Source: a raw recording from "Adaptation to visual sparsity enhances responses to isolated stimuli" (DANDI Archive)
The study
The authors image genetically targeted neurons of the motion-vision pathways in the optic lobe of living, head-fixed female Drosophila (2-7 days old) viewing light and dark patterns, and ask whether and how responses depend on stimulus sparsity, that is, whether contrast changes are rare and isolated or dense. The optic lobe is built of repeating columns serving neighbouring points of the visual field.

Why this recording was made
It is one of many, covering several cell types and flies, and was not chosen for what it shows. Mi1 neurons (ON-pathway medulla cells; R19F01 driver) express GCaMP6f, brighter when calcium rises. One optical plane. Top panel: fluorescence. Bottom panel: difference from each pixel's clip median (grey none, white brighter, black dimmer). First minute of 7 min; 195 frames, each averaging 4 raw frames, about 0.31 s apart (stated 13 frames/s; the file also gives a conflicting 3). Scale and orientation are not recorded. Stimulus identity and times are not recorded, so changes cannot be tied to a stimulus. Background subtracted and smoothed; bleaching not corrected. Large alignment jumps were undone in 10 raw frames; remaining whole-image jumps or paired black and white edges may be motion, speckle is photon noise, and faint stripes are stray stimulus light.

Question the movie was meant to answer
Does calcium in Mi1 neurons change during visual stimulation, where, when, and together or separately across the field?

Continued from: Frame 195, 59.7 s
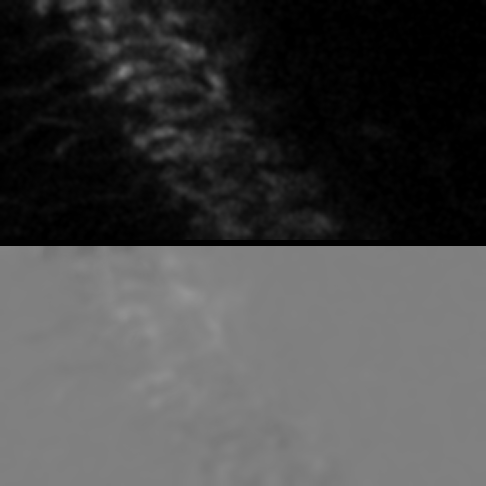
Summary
Mi1 cells relay brightness increases within medulla columns. In other work, light relieves them of inhibition; they depolarise, calcium enters and they excite T4. Here, calcium alternated between near rest and brief surges. After band-wide elevation at 0 s, partly separate rises and a largely shared transient at 4.6 s, it swept along the band from beyond the tuft at 7.4 to 8.0 s, and the opposite way at 12.9 to 13.5 s. Sweeps away from the tuft followed near 20.0, 32.0, 44.3 and 56.6 s, and toward it near 25.5, 37.5 and 50.2 s. Each direction recurred about every 12 s. Sweeps crossed in about half a second, and clearance usually took about a second. Between them, narrow groups of arbors responded alone at 12.0, 29.5, 33.5, 35.1 and 42.8 s. The regular alternation suggests a bright edge moving each way. By 59.7 s only a weak residue remained.

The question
The movie answers partly. Mi1 calcium clearly changes throughout the arbor band and in neurites. Columns respond in sequence during sweeps, nearly together in one broad transient (4.6 s), and separately in local events (33.5, 35.1, 42.8 s). At 12.9 s calcium is high only at the leading end; by 25.5 s a similar front has spread across most of the band; at 45.2 s the last-recruited cluster is brightest during an opposite sweep. The near-baseline band at 59.7 s shows that these rises reverse, so bleaching alone cannot explain them. A Mi1 recording from another fly also shows surges 5 to 7 s apart whose order alternates, which favours a shared stimulus over spontaneous activity. Without stimulus times, visual drive is still inferred, and the effect of sparsity cannot be judged. Column boundaries are also inferred, and tissue shifts limit weak changes.

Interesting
1. Arbors on both sides of the band rise together while flanking arbors stay low (33.5, 42.8 s). One Mi1 cell's layers may share excitation. Confidence is moderate, because cell identity is unresolved. Sparse labelling of single cells, with local flashes, would test this.

2. Arbors away from an active front fall slightly below rest, by about a tenth, at 12.9 s. Surround inhibition could sharpen columnar responses, but confidence is low because a focus shift could do the same and no clear new dip accompanied the front at 37.2 s. Local spots and annuli, imaged with a calcium-insensitive reference protein, would separate these; blocking candidate inhibitory inputs would test the mechanism.

3. The tuft, loop and mid-band stay raised until about 59.4 s, longer than the columns recruited last. This could reflect fresh local input or slower calcium clearance. I favour input, with moderate to low confidence, since a strand gained signal near 58.2 s. Repeating isolated edges with known timing, alongside voltage imaging, would distinguish them: slow clearance should recur after every edge without renewed depolarisation.

